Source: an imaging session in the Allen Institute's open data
# Still pictures, a film and a sprint recruit different inhibitory cells in mouse visual cortex

Averaged together, the inhibitory neurons in this patch of visual cortex became only slightly less active when a blank screen gave way to a stream of pictures. Beneath that average, half of them changed their level of activity. Cells near the brain surface tended to be turned down, deeper cells tended to be turned up, and they stayed that way for an hour. When a film followed, the population divided again, almost without regard to the first division. Many cells that the pictures had left nearly unmoved reached their highest activity of the session.

The mouse added an experiment of its own. Partway through, it largely gave up its task and began sprinting at about a metre per second. This exposed inhibitory cells that ordinary running excites and sprinting suppresses. In this animal, ordinary running or a change of picture moved most inhibitory cells the same way, whereas prolonged viewing and sprinting pulled them apart.

## The circuit and the experiment

Other work has established a division of labour among the inhibitory cells of upper cortex. Parvalbumin (PV) cells inhibit the cell bodies of excitatory neurons, and somatostatin (SST) cells inhibit their dendrites. Cells containing vasoactive intestinal peptide (VIP) mostly inhibit SST cells, which inhibit them in return. Layer 1, just under the surface, holds its own inhibitory cells, many marked by the gene NDNF. They sit among the tips of excitatory dendrites, where feedback from other areas arrives.

Here all these classes could carry the calcium indicator jGCaMP8s, so they were seen together but cannot be told apart. Every assignment to a class below is a guess. The Allen Institute imaged eight planes of primary visual cortex, nominally 20 to 278 µm deep, about 11 times a second, in one adult male mouse. The findings concern 424 cell bodies that stayed in view, with cells visible in two planes counted once. Activity is given as percent change in fluorescence (ΔF/F), whose zero is a baseline and does not mean silence, and differences as percentage points.

The mouse was at a late stage of training in change detection. One of eight natural images flashed for 250 ms every 750 ms, and licking when the image changed earned water. No flashes were omitted. Five minutes of grey screen preceded and followed the hour-long task. Then a 30-second film clip played ten times.

For the first 36 minutes of the task the mouse ran at a median 34 cm/s, halting to lick. It caught 114 of 169 changes (67%) and licked at 6% of comparable repeats. Afterwards it scored on only 14 of 70 changes, and until the film began it spent 40% of its time above 85 cm/s. The lick sensor fired rhythmically during these sprints, probably from body contact, so comparisons of hits and misses use only the earlier period. Because early licks postpone a change, almost all the later changes came between sprints.

## 1. The pictures shift inhibitory activity from layer 1 to deeper cells

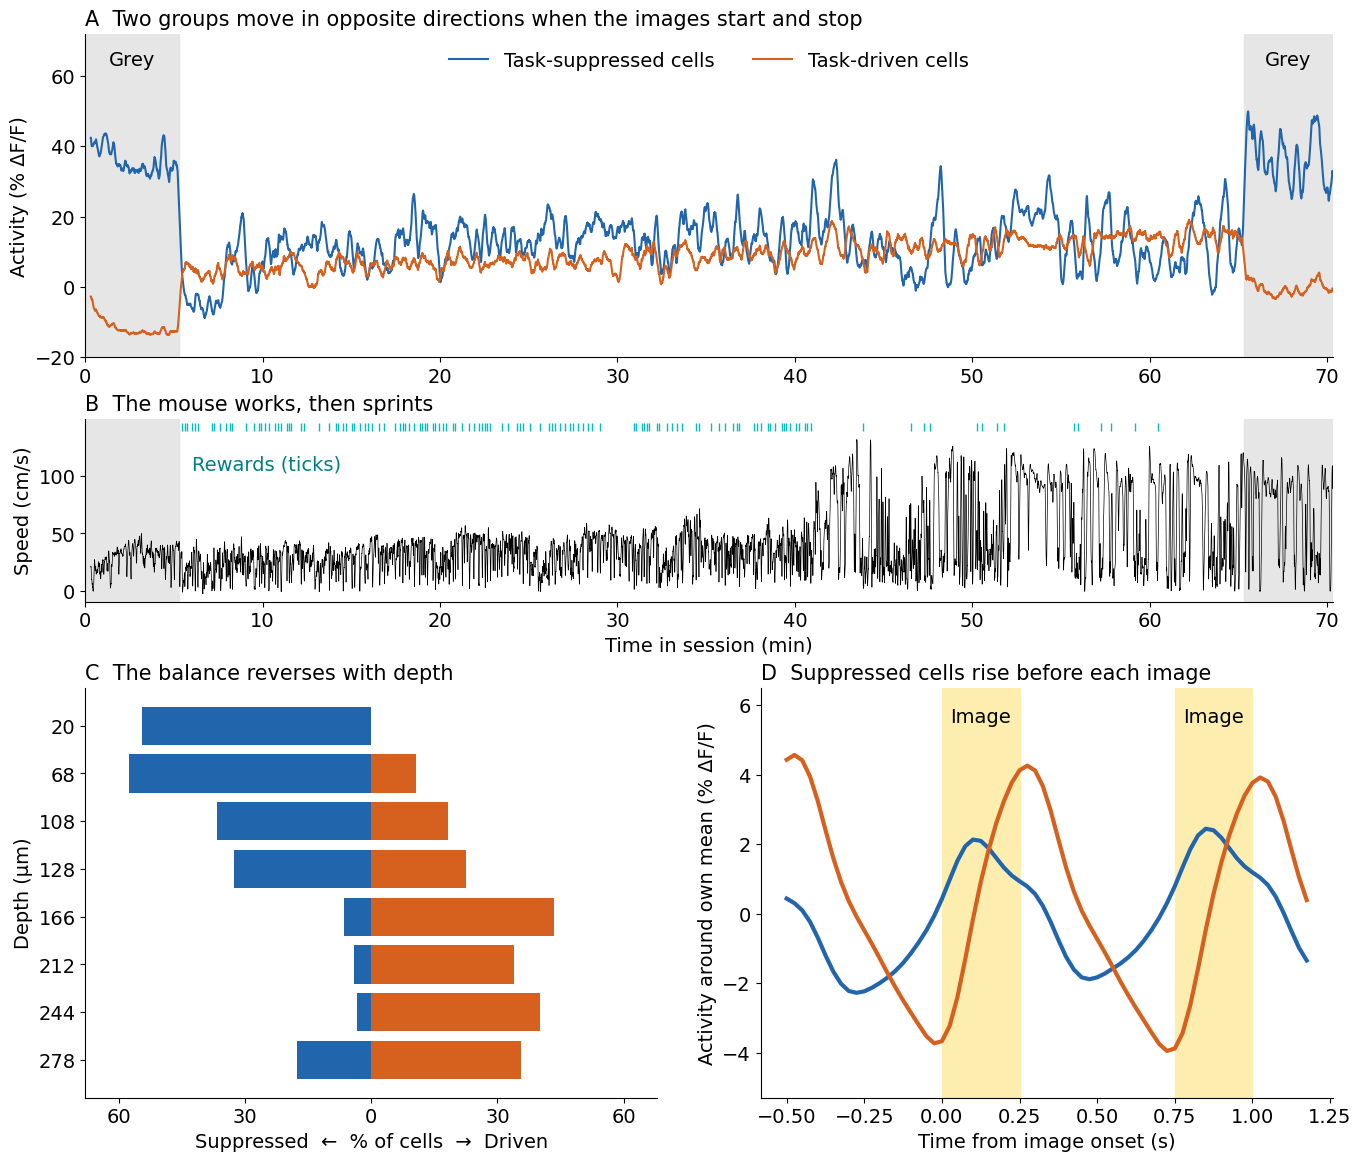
Compared with grey screen at matched running speeds, 118 cells (28%) were persistently suppressed during the task, by a median of 21 points. Another 108 (25%) were driven, by a median of 13. Arbitrary moments within the task produced such steps in under 5% of cells. The population mean fell by just 4 points. Each cell's step at the start of the task was largely undone at the end (rank correlation 0.74), although by then the mouse had stopped working. The shift therefore seems to depend on the pictures more than on the effort to earn water.

Depth strongly predicted the direction. At 20 and 68 µm, roughly layer 1, 57% of cells were suppressed and 4% driven. None of the 43 cells in the top plane was driven. From 166 µm down, 9% were suppressed and 40% driven. The gradient was imperfect, since a fifth of the deepest plane's cells were suppressed. It held whether the glow of surrounding fibres, the neuropil, was left in or subtracted in full.

One possible mechanism is that the pictures excite deeper inhibitory cells, which then inhibit the superficial ones. SST cells, whose axons climb to layer 1, control the sensory responses of NDNF cells in auditory cortex (Abs et al., 2018, Neuron). In visual cortex, SST and VIP cells prefer opposite ends of the contrast range (Millman et al., 2020, eLife).

This session does not support a simple seesaw, however. Images that drove the one group hardest did not suppress the other most (correlation +0.35 across eight images, not significant). From flash to flash the groups were only weakly related. A loss of excitation to the superficial cells remains possible.

## 2. Suppressed cells climb back in every gap

The two groups were out of step within each flash cycle. Task-driven cells rose with the image and peaked at about 275 ms. Task-suppressed cells were lowest at about 475 ms, climbed through the rest of the gap, and turned down about 100 ms into the next image. This climb appeared in 76 of the 118 suppressed cells and in only 2 of the 108 driven cells.

The end of the task showed what these cells do when no picture comes. While the mouse ran steadily at about 100 cm/s, the flashes stopped and the suppressed cells rose from 14% to about 40% ΔF/F. They crept upward at first, then jumped by about 15 points 1.7 seconds after the last image appeared, and stayed high through five minutes of grey. The jump coincided with a brief blip in the driven cells, so it may have had a trigger of its own. The ripple during the task, about 4 points, was a small fraction of the whole rise.

VIP cells are known to ramp up between familiar images in this task, and further when an image is omitted (Garrett et al., 2020, eLife). Here ramping also occurred in 47% of cells at 20 µm, where VIP cell bodies are expected to be scarce, so it probably extends to other classes. A ramp can look like anticipation, and one ending cannot rule that out. But the suppressed cells were about as active before the first picture had appeared, which suggests a plainer reading: these cells are active on a blank screen, and each picture interrupts their recovery.

## 3. The film divides the population along a different line

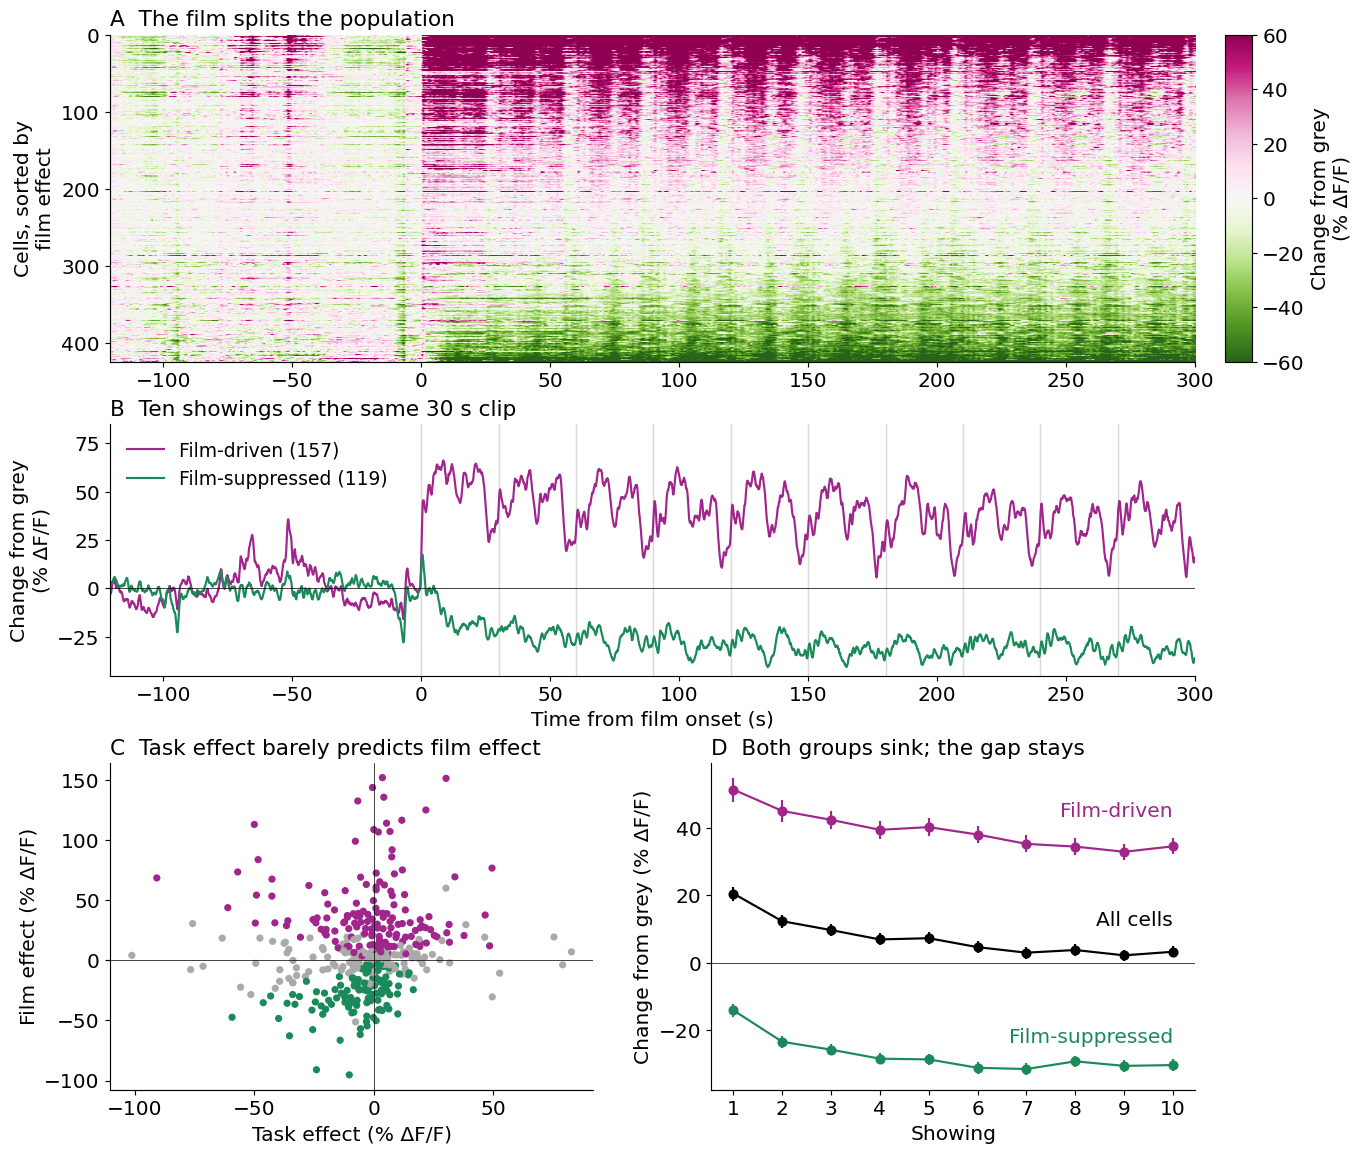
The film drove 157 cells (37%) above their grey-screen level, by a median of 31 points, and suppressed 119 (28%), by a median of 26. These figures compare matched running speeds. For 42% of all cells the film was the most active of the session's fifteen five-minute periods. For 21% it was the least active. The film came only at the end, so the effects of its motion, content and novelty cannot be separated.

A cell's sustained response to the pictures said little about its response to the film (rank correlation 0.18). Of the 118 task-suppressed cells, 34 were driven by the film and 40 were suppressed again. The depth trend even leaned the other way. In the three deepest planes 47% of cells were film-suppressed, against 17% above, although this trend was uneven from plane to plane. Within a plane, close neighbours were no more alike than other cells.

Film-suppressed cells were still visual. They rose briefly at film onset, sank below their grey-screen level only after about six seconds, and 97% went on following the clip from their lowered baseline. They tended to rise and fall at the same scenes as the film-driven cells (correlation 0.57 between group averages, or 0.26 with the neuropil fully subtracted). Some shared visual input thus seems to ride on top of opposite sustained offsets.

The division had a forerunner more than an hour earlier. During the opening grey screen, cells fluctuated together with the cells that would later share their response to the film. The film responses of a cell's partners in other planes predicted its own with a rank correlation of about 0.5, where shuffles rarely exceeded 0.16. Running, depth and population-wide fluctuations did not account for this. The film probably pushes on a standing arrangement of cells with common inputs, perhaps cell classes that inhibit each other.

Tissue movement is a real rival here, because cells seen in two planes revealed a shift of focus during the film's first minute or two. It could have moved a typical cell by about 11 points, and the two views agreed on the sign of the film response in only 21 of 30 cells, so individual labels are uncertain. But a cell's sensitivity to focus did not predict its film response (correlation −0.06), and allowing for the shift preserved the sign in about nine in ten driven and suppressed cells. The neuropil around suppressed cells did not darken on average.

## 4. Repetition lowers the response and leaves the division

When the film began, the mouse braked from a sprint to a standstill. During that first showing the population stood about 20 points above its grey-screen level. The excess was 12 points on the second showing and 3 on the tenth, and 80% of cells ended lower than they began.

Both groups sank. Film-driven cells went from 51 to 35 points above grey, and film-suppressed cells from 14 to 30 points below. The gap between them stayed between 64 and 69 points on every showing. These groups are defined over the whole film, and they hide a steeper fall in the cells that started highest. The fifth of cells most driven on the second showing lost 35 points between the first and the tenth, against 12 for the rest. After five minutes the average was nearly back to its blank-screen value, while many individual cells were far from theirs.

The mouse sped up over these minutes, but allowing for speed left the decline intact. Of 30 cells seen in two planes, 24 declined in both views, which a focus shift alone would not produce. The neuropil faded too, so dimming by increased blood volume may contribute.

One guess is that the sudden film triggered a burst of arousal that lifted most cells and then wore off. Adaptation could do the same, and would fit the larger loss in the cells that started highest. There is no pupil measurement here to decide. Over days, familiarity lowers PV activity and raises SST activity in layer 4 (Hayden et al., 2021, Journal of Neuroscience). The change over minutes seen here looks different, because it ran mostly in one direction. Whether this mouse had seen the clip before is not recorded in these data.

## 5. Sprinting suppresses some cells that running excites

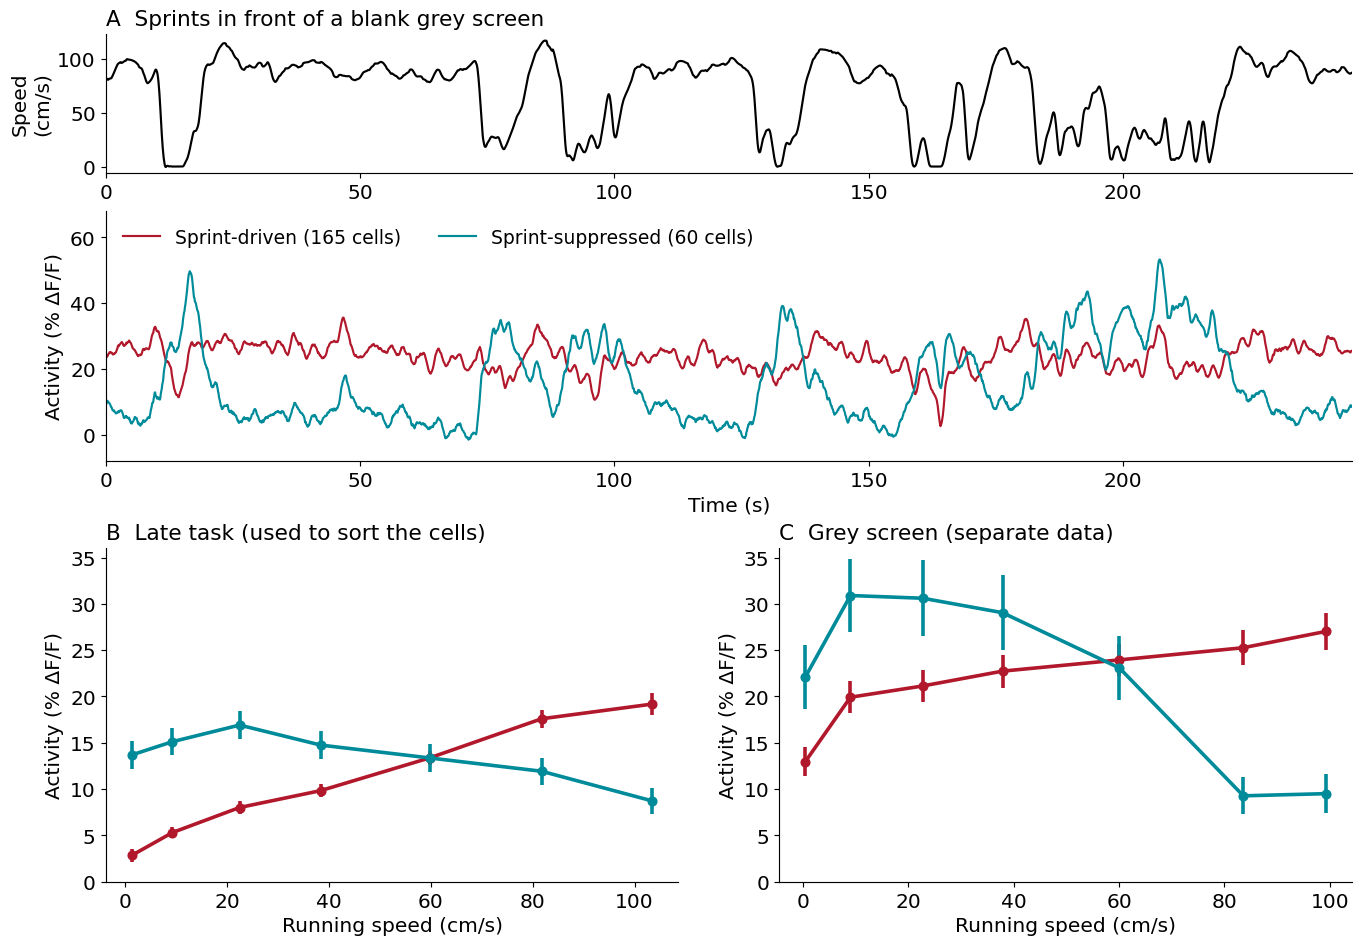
At ordinary speeds the cells largely agreed. While the mouse was working, 81% were more active during running than during halts, and fewer than 1% were less active. Most halts followed a reward, but unrewarded halts lowered activity by a similar amount. This fits earlier reports that locomotion activates PV, SST and VIP cells alike during visual stimulation (Pakan et al., 2016, eLife).

Sprinting broke the agreement. Above 85 cm/s, compared with 15 to 50 cm/s, 165 cells (39%) rose further and 60 (14%) fell, each by a median of 7 points. Of those 60, 39 had been significantly excited by ordinary running earlier in the session.

The later grey screen provided an independent test. All 60 cells fell again during sprints, as did 65% of the whole population to varying degrees. The 60 averaged 22% ΔF/F at a standstill, 30% at moderate speed and 9% in a sprint. Their suppression therefore needs no pictures. The sprint-driven cells depended more on vision, gaining only 3 points on grey. Neither neuropil nor sensitivity to focus explained the differences among cells.

Sprinting and the film tended to favour opposite cells. Among film-suppressed cells 64% were sprint-driven, against 22% of film-driven cells. Inhibitory subtypes are known to differ systematically in how they follow brain state (Bugeon et al., 2022, Nature), so this may reflect cell type. A speculative mechanism is that one set of cells tracks locomotor drive and, at the highest speeds, inhibits another. Alternatively, the sprint-suppressed cells may track attention to the surroundings, which could lapse during a long, steady run. The sprints were steady and the slower spells mostly stop-and-go, so speed itself need not be the cause. In either case, the label "activated by running" holds for these cells only during some kinds of running.

## 6. The cells register changes that the mouse ignores

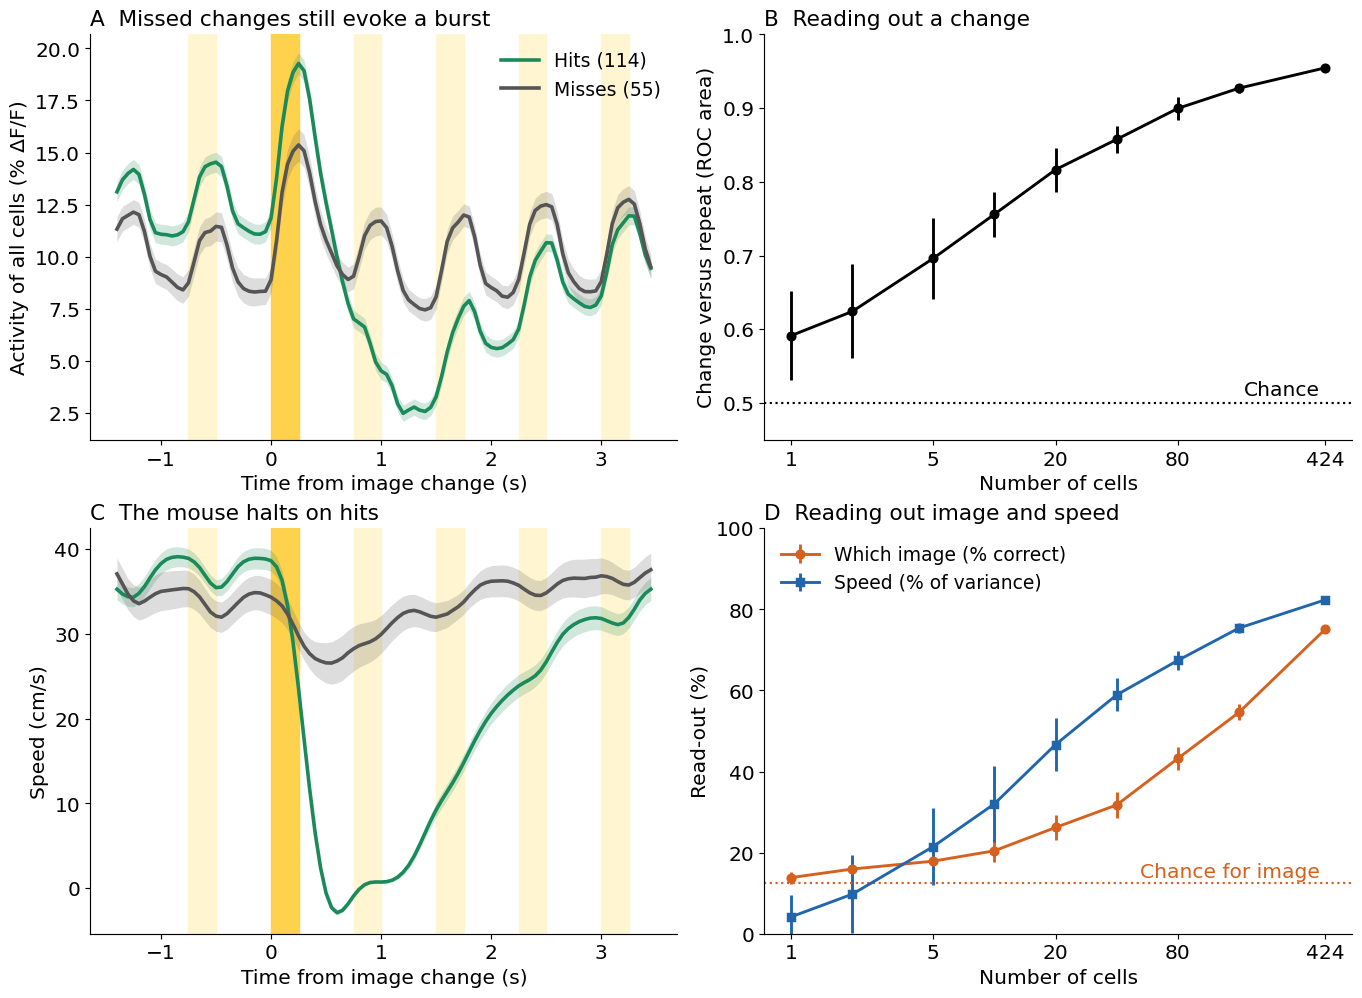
A changed image evoked twice the population response of the same image repeated, 6.3 points against 3.2. The enhancement was significant in 69% of cells, or 47% with the neuropil fully subtracted, and it included many task-suppressed cells. Probably the new image recruits excitatory inputs that repetition has not yet adapted.

This signal depended little on the decision. On a scale where 0.5 is chance and 1 is perfect, the population separated changes from repeats in held-out trials at 0.96 for hits and 0.94 for misses. It still scored 0.96 between sprints, after the mouse had largely given up. Repeats that drew a mistaken lick scored only 0.59 against other repeats. The mouse caught changes to two of the images only 20% and 35% of the time, against 62% to 91% for the rest. Yet the cells signalled changes to those two just as well (0.97 and 0.96). Most misses therefore seem to arise in how the signal is used, although inhibitory cells are only an indirect witness to what the cortex sends onward.

Behaviour did leave some marks. The change signal was somewhat stronger on hits, when the mouse was already braking. Activity was also higher in the 1.5 seconds before hits than before misses, 12.4% against 9.9%. That link was weak once image, speed and recent history were allowed for (correlation 0.21, p about 0.01), and may reflect alertness.

After a reward, population activity dropped from about 12% to 3% ΔF/F. Task-driven cells answered the next flash with only 1.7 points, against 6.4 during running and 5.1 during unrewarded halts, and had recovered by the flash after that. Stopping alone probably does not explain this. Drinking may change cortical state, or the mouse may simply narrow its eyes.

## 7. Nearly every cell is visual, but few say much about the picture

Almost no cell ignored the screen. With thousands of flashes available, 99% showed some activity locked to them, or 91% with the neuropil fully subtracted. Under that stricter treatment fewer than 1% followed neither the flashes nor the film. Cells that never lit up would have been overlooked, however.

Each cell carried little about which picture was showing. About four in five preferred some images to others, but image identity explained about 1% of the variation in a typical cell's single-flash response, measurement noise included. From the rise evoked by one flash, 20 random cells identified the image 26% of the time, where chance is 12.5%. It took 160 cells to reach 55%, and all 424 reached 75%. When activity lingering from earlier flashes of the same image was also allowed to count, the full population reached 95%, and even the neuropil alone reached 90%.

Signals shared by many cells were available from small groups. Twenty cells detected a change with a score of 0.82, and 80 cells with 0.90. On the same scale, twenty cells told two images apart at only 0.71, although the whole population reached 0.98. Twenty cells accounted for 47% of the moment-to-moment variance in running speed, and all cells for 82%. This is what one would expect if inhibitory cells pool many excitatory neighbours with different preferences, so that picture detail is diluted and common signals survive.

## What the session suggests

In this one mouse, pictures, film and sprinting each raised some inhibitory cells and lowered others, and they chose substantially different sets. Because inhibitory classes contact different parts of excitatory neurons, such exchanges could change which inputs those neurons respond to without much altering total inhibition. For example, the pictures may weaken the inhibition that layer 1 cells impose on incoming feedback. That is a hypothesis, since no excitatory cells were recorded. It predicts that the film-driven, film-suppressed and sprint-suppressed groups will prove to contain different molecular types.

